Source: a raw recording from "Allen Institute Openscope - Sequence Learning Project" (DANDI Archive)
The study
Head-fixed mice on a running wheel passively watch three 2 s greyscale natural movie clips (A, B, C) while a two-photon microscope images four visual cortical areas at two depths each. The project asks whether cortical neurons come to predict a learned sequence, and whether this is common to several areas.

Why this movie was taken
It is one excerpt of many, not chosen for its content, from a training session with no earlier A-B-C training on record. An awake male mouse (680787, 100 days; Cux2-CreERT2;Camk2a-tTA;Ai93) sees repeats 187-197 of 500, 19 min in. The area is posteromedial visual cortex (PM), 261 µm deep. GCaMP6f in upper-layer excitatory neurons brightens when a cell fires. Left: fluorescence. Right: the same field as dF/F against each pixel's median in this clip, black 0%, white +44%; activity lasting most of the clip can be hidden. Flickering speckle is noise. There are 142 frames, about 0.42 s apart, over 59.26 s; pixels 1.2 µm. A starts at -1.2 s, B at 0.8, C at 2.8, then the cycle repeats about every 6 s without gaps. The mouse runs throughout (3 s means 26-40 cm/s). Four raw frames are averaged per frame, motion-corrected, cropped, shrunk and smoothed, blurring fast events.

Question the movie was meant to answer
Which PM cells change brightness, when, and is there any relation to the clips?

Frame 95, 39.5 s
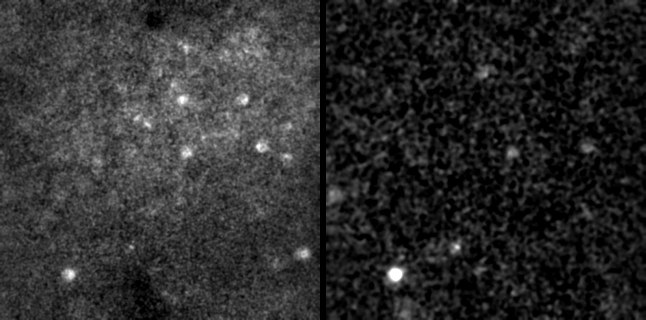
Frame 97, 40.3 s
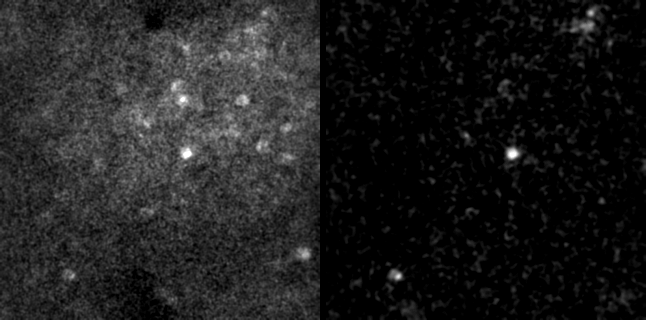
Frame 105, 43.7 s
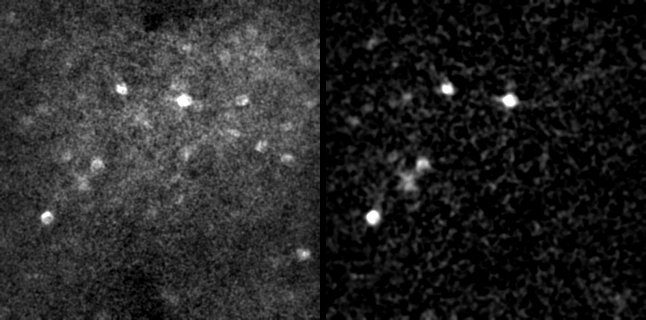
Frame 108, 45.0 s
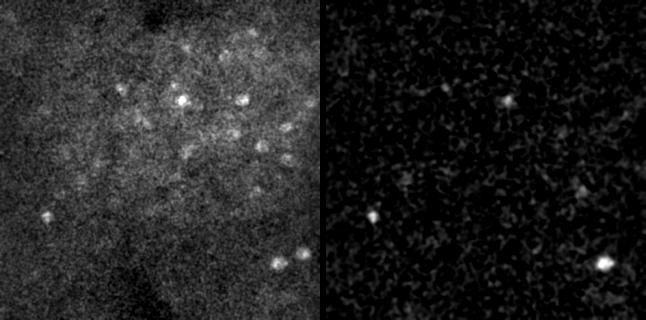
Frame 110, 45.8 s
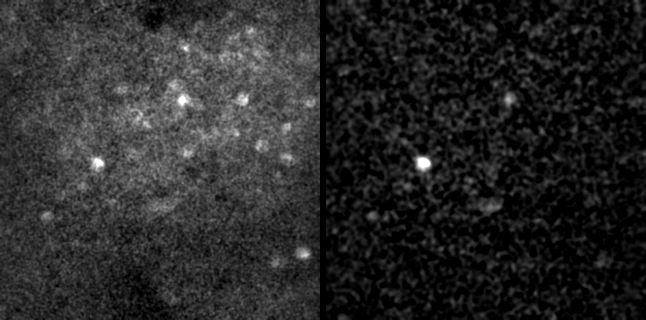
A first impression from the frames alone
A C response seems to switch on two thirds of the way through the minute and then repeats in four cycles running. This soma is strong in frame 1, in A, and no clear rise is reported in the next six Cs. It then brightens in four consecutive Cs: 39.5-40.3 s, 45.4 s, 51.3-53.0 s (with a second peak at 53.8 s in A) and 57.2-58.4 s. The notes use two names for this position, so the run was not recognised as one late-starting response. The images in C did not change, so something upstream probably did: slow gain or state, adaptation elsewhere, or plasticity during exposure. A minute cannot show learning, but appearance partway through repeated exposure is the event this project looks for.

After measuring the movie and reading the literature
An unreliable clip-C cell, not newly switched on
One mouse visual-cortex cell brightens clearly in the last four of ten showings of the same film clip, but fainter rises at the same moments of the clip can be seen in three earlier showings, so it looks like an unreliable cell whose response strength varies rather than one that has just begun to respond.

The first reader saw a cell in posteromedial visual cortex start answering clip C two thirds of the way through the minute. The headline is nearly right: in one soma, the last 4 of 10 Cs are the 4 largest (mean dF/F 21, 9, 37, 10% against -3 to 8% before), though one small-ROI setting puts the first C level with the second of them. Focus, position and baseline do not step at 39 s, and a second cell about 8 px away adds nothing here.

'Switching on' is not supported. Before 39 s, all 5 frames above 7% lie in C, in 3 of the 6 early cycles, and the 3 above 10% fall 0.6, 1.4 and 0.6 s into the clip, where the later strong events also fall. The early cycle profile fits the late one best at zero lag, rank 1 of 28, with or without the first cycle. These rises are only two to three noise units. Label permutation gives p=0.027 for cycles 1-6 but 0.07 for cycles 2-6, and C locking of this cell over the whole clip (p=0.002) does not survive correction for 105 cell-clip pairs (0.21). So the early response is likely, not certain.

Frame 1, read as an A response, resembles the tail left in A by the ninth C response. That a strong C response preceded the clip is my inference; the excerpt cuts off its start.

The cell was found again in two later sessions. On day 102, with the mouse still, it answered 0 of 10 Cs. On day 110, in random order, both of its two events were in C, 2 of 8, at +0.5 and +1.4 s. Few events, but they fit an unreliable neuron that keeps its moments in the film.

The late run is weak evidence of change: a change point gives p of about 0.05 before choosing the cell. Serial dependence is borderline (rank p=0.05, raw p=0.18). Upward steps exceed chance in this movie (11 against 3.8), so a slow shared rise may contribute. Running and field brightness explain little; pupil, the full 500 repeats and any mechanism are untested.

The nearest paper opened, PMC8397750, describes stable timing with variable gain in V1 movie responses; PMC10849505 and PMC9481246 describe slow within-session and state-dependent change. No paper for this dataset was found. What remains is one PM cell showing a known kind of variability.

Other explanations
Within the best explanation, two versions are not separated: (a) late clustering by chance and post-hoc choice (single-cell change point p 0.04-0.06 before choosing among cells); (b) slow shared gain or arousal (population activity by thirds 2.18, 2.45, 3.15 and an excess of up steps; but C amplitude correlates weakly with other cells r=0.31, field brightness -0.02, running -0.30, n=10; pupil unavailable).
Separate rivals:
1. Activity not driven by C that happened to fall there (about 15%). For: corrected p=0.21, 0 of 10 Cs on day 102. Against: matching early and late phase, 2 of 2 day-110 events in C.
2. A true onset of response, including plasticity (about 7%). For: early rises are 2-3 noise units, and cycles 2-6 alone p=0.07. Against: early timing match, frame 1, no persistence on day 102 (though the mouse ran here and was still then).
3. Artefact (about 3%): against, checks.

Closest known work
Nearest: PMC8397750 (Xia et al. 2021; opened, passages): V1 neurons answer repeated natural movies in sparse, precisely timed, stochastic episodes, with stable timing and unstable gain across weeks. Same: fixed moments, variable gain. Left as new here: only the setting, one PM cell over one minute of an A-B-C sequence.
PMC8397766 (opened, passages): movie responses drift across sessions with within-session trial variability. Differs: V1, weeks.
PMC9481246 (opened, passages): behavioural state changes alter movie responses within and across blocks. Differs: electrophysiology, populations.
PMC10849505 (opened, passages): slow drift of sequence-element responses within one session. Differs: V1, population decoding.
PMC4534383 (opened, passages): shared multiplicative gain and additive offset. Differs: other stimuli and methods.

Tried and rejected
- Axial or lateral shift, bleaching, changed baseline: no step at 39 s.
- Two cells at one position: a second cell lies about 8 px away and is active in later sessions, but is about zero here.
- Single-ROI traces in the later sessions mixed the two cells; replaced by a template fit.
- Running, field brightness, population activity as drivers: weak at n=10.
- Processing: four-frame averaging can merge or flatten brief peaks but cannot create C locking or a late run. The right panel's floor and display scale hide rises near the noise, which made the early Cs look empty. Excerpting removed the start of the frame-1 event and 490 or so other repeats, and can by itself make a fluctuating response look like a late onset.
- Day-102 step count (28 up, 0 down) probably reflects a global trend, cause not traced; not used.

